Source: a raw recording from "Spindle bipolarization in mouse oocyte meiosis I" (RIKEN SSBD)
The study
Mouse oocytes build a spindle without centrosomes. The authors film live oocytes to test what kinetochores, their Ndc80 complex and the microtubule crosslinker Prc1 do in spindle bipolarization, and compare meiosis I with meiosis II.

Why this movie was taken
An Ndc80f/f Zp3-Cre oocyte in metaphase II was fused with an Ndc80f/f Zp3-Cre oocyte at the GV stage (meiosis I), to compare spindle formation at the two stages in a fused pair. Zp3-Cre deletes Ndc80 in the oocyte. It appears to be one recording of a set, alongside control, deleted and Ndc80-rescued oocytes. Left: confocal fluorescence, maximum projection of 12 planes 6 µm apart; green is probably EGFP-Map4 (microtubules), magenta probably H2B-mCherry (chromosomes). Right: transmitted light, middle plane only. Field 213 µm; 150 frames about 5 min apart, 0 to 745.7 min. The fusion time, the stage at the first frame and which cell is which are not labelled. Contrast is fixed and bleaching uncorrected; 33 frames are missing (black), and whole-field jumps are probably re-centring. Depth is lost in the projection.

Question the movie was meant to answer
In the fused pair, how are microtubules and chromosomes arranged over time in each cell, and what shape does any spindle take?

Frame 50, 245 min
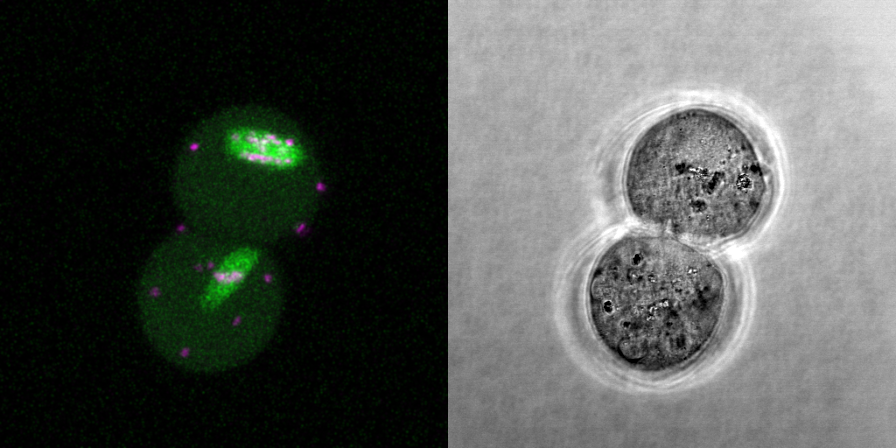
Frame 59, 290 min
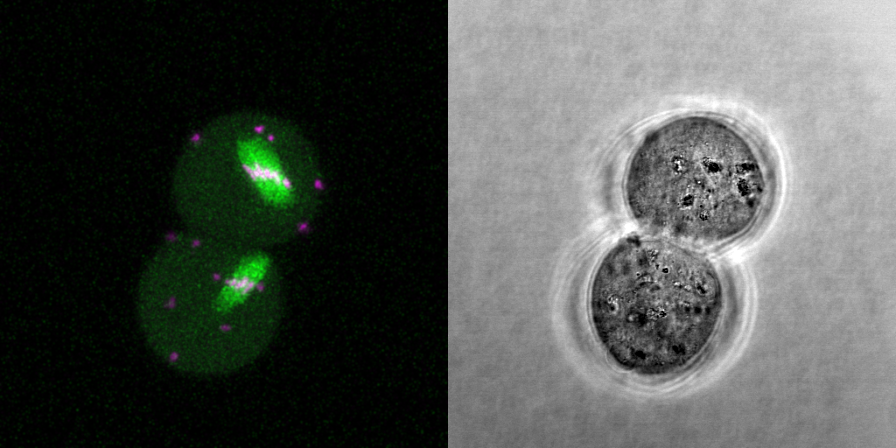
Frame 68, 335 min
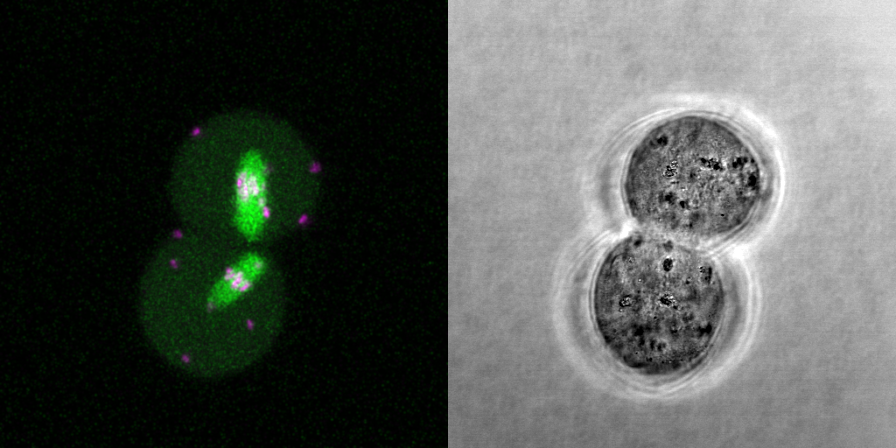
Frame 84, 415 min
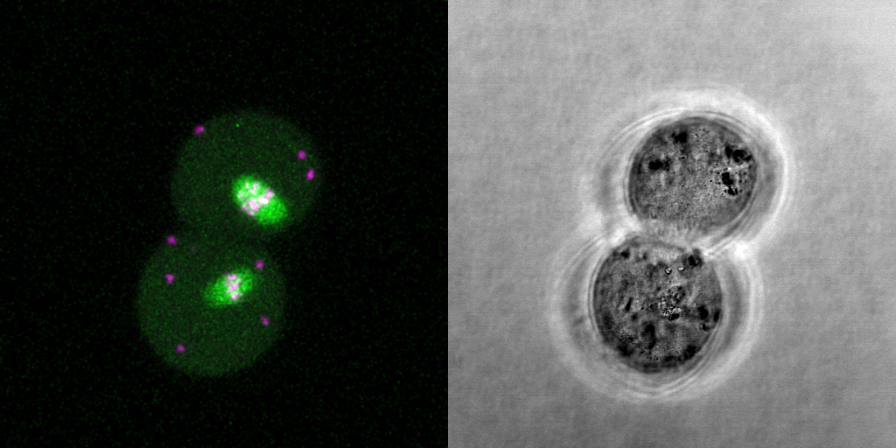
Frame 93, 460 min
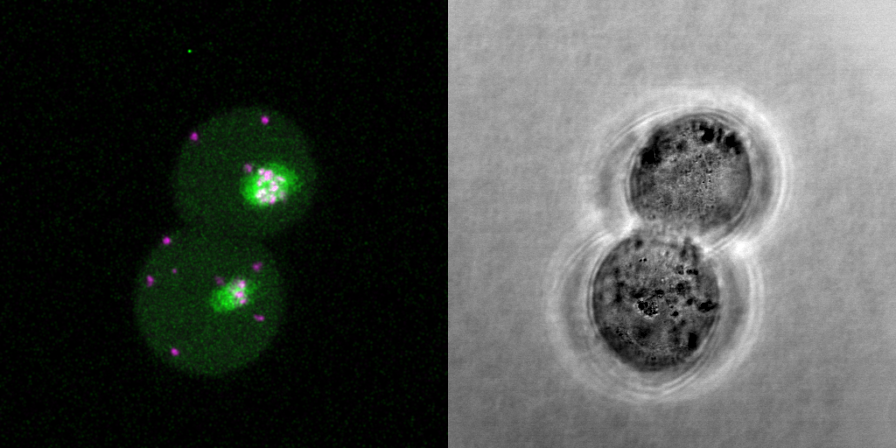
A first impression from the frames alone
The two spindles point a pole at the same stretch of the fusion junction while the metaphase II spindle leaves its cortex. Seen: from about 245 min the meiosis I spindle keeps one pole close to the junction. The metaphase II spindle reverses its earlier travel, moves inward and brings a pole to the opposite side of that stretch by 315 min. At 315-400 min the two poles lie nearly end to end, roughly 10-12 µm apart in projection by eye. My notes describe the two movements separately, not their coincidence. Known: metaphase II spindles are normally held at the actin-rich cortex. Inference: the cytoplasmic bridge may lie at this stretch, and flow, actin contraction or microtubule contact through it could draw both poles together. Chance or an overlap created by projection remains possible.

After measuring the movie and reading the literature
Roaming spindle briefly meets its neighbour at junction
In one fused pair of mouse eggs, the mature egg's spindle travelled around its cell and for about an hour held one end within about 11-13 µm (in flattened images) of the other egg's spindle, and this single meeting does not show whether anything drew them together.

No depth, actin or membrane information and no second fused pair is available, so the cause cannot be tested. What follows is one meeting in one pair.

The upper cell is a metaphase II oocyte, the lower one a meiosis I oocyte; they stay a dumbbell throughout. The first reader saw the two spindles point a pole at the same part of the junction and suggested that a cytoplasmic bridge might draw them together.

In projection the approach is real. The gap between inner poles falls from about 53 µm to 10.8-12 µm, stays at or below 13 µm for frames 65-76 (320-375 min), and is 43 µm by frame 87. The poles are still 7-9 µm apart along the contact, and the axes differ by 38-54°: a near meeting rather than end-to-end alignment.

The metaphase II spindle is a traveller. In frames 1-35 it moves about 290° round its cell while cortical chromosome dots shift by roughly 10-20°, so the cell is not simply rolling. It visited the junction twice, and only the second visit paired poles. The meiosis I pole was at the contact by about frame 53 and did not shift as the other arrived; pole displacements are uncorrelated (r=-0.14).

Is one meeting surprising? Time-shifting one track gives as long a meeting in 22% of cases. Rotating or mirroring the track gives some approach in 48%, or 34% of tracks that stay inside the cell. But a dwell as long as this occurs in only 12%, and 3% of those inside the cell. Both spindles are also brightest when closest, and both poles withdraw together. These results go against pure chance. They are post hoc, from one track, and depth changes could cause the brightening.

Projection could have produced part of the finding. A spindle sliding over the upper or lower cortex would appear to move inward, and poles at different depths would appear close. The spindle foreshortens strongly at frames 85-95, and granules inside the outlines hint at different depths. So leaving the cortex is not shown.

No bridge was located: the seam is dark along its measurable length and no strand joins the poles, though a narrow bridge could be missed. Cytoplasmic signals converge hours earlier, then diverge.

The source reports bipolar meiosis I spindles in 10 of 10 fused pairs; no passage found describes spindle positions. The nearest opened paper, PMC8448345, shows spindles circling the periphery in 10/35 activated, Plk1-inhibited oocytes.

Commitment: coincidence about 65%, a preference of each spindle for the contact zone about 17%, attraction through a bridge about 10%.

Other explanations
1. Each spindle is independently favoured at the contact zone (cortical actin, adhesion or shape there), about 17%.
For: the meiosis I pole stays for 2-3 h, the other spindle visits twice, and the long dwell is unusual (3-12%).
Against: the two visits differ in orientation, and the metaphase II spindle leaves both times. Test missing: actin or membrane label, other pairs.

2. Mutual attraction through a bridge (flow, actin or microtubules), about 10%.
For: the pair underwent fusion treatment; the green cytoplasm ratio goes from 1.31 to about 1.0 over frames 1-43; both spindles brighten together; the dwell is long.
Against: no open patch in the dark seam (about 0.7-0.9 of flank brightness; a narrow bridge or one masked by the spindles could be missed); no strand between the poles; no reciprocal movement on approach; the ratio later diverges to 0.81.

3. Whole-cell rolling, about 3%.
Against: in frames 1-35 the spindle turns about 290° and the dots roughly 10-20°. During the approach (52-76) transmitted-light texture turns about -35° while the spindle bearing turns about +130°. Not against: texture turns -34° in the same sense as the spindle's departure (76-98), so bulk rotation may contribute to leaving. The bearing is unreliable when the spindle is near the cell centre (frames 62-72).

4. Mainly a projection effect with the poles at different depths, about 5% as the whole account. As a contributor to apparent closeness or inward movement it is about 60% likely and overlaps the leading explanation. The metaphase II spindle foreshortens to 22-27 µm at frames 85-95.

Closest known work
Nearest: PMC8448345 (opened, passages read). The metaphase II spindle is normally held close and parallel to the cortex by actin-driven flow; in activated oocytes treated with the Plk1 inhibitor Bi-2536, 10/35 spindles 'engaged in a spin around the cell periphery'. Same: a meiosis II spindle travelling round the cell. Differs: drug-treated, activated, unfused, no second spindle.

PMC7253481 (source; opened, passages read): same experiment, reports bipolarity only.

PMC3179692 (not opened; search opening only): chromosomes induce cortical actomyosin caps. Background.

Left as new: the roaming in an Ndc80-deleted fused oocyte and one hour-long near meeting of poles, in one pair. Searches for paired spindles in fused oocytes returned no pole-to-pole approach; they cover titles and abstracts of open papers only.

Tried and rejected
- Bridge search by junction brightness: no open patch; flanks serve as control, and no known bridge was available as a positive.
- Strand between poles in brightened green channel: none seen.
- Coupled pole movement: r=-0.14.
- Whole-cell rolling: cortical dots and polar correlation of transmitted light. Control: an added 15° was recovered as 14°, against -1° unrotated. Correlation is weak in early frames (median 0.16-0.19).
- Mirroring the upper spindle across the pair axis gives a minimum gap of 25 µm: the poles do come to the same side, which goes against pure chance, though it is one configuration.
- Rotated or mirrored track null: mixed result, reported in full.
- Granules as depth gauge: suggestive only.
- Cytoplasm ratio as fusion test: ambiguous, because envelope breakdown releases H2B and spindle loss can release Map4.
- Other movies: no fused pairs.
- My first draft put coincidence at 80% and called attraction 'not supported'; lowered after a check.

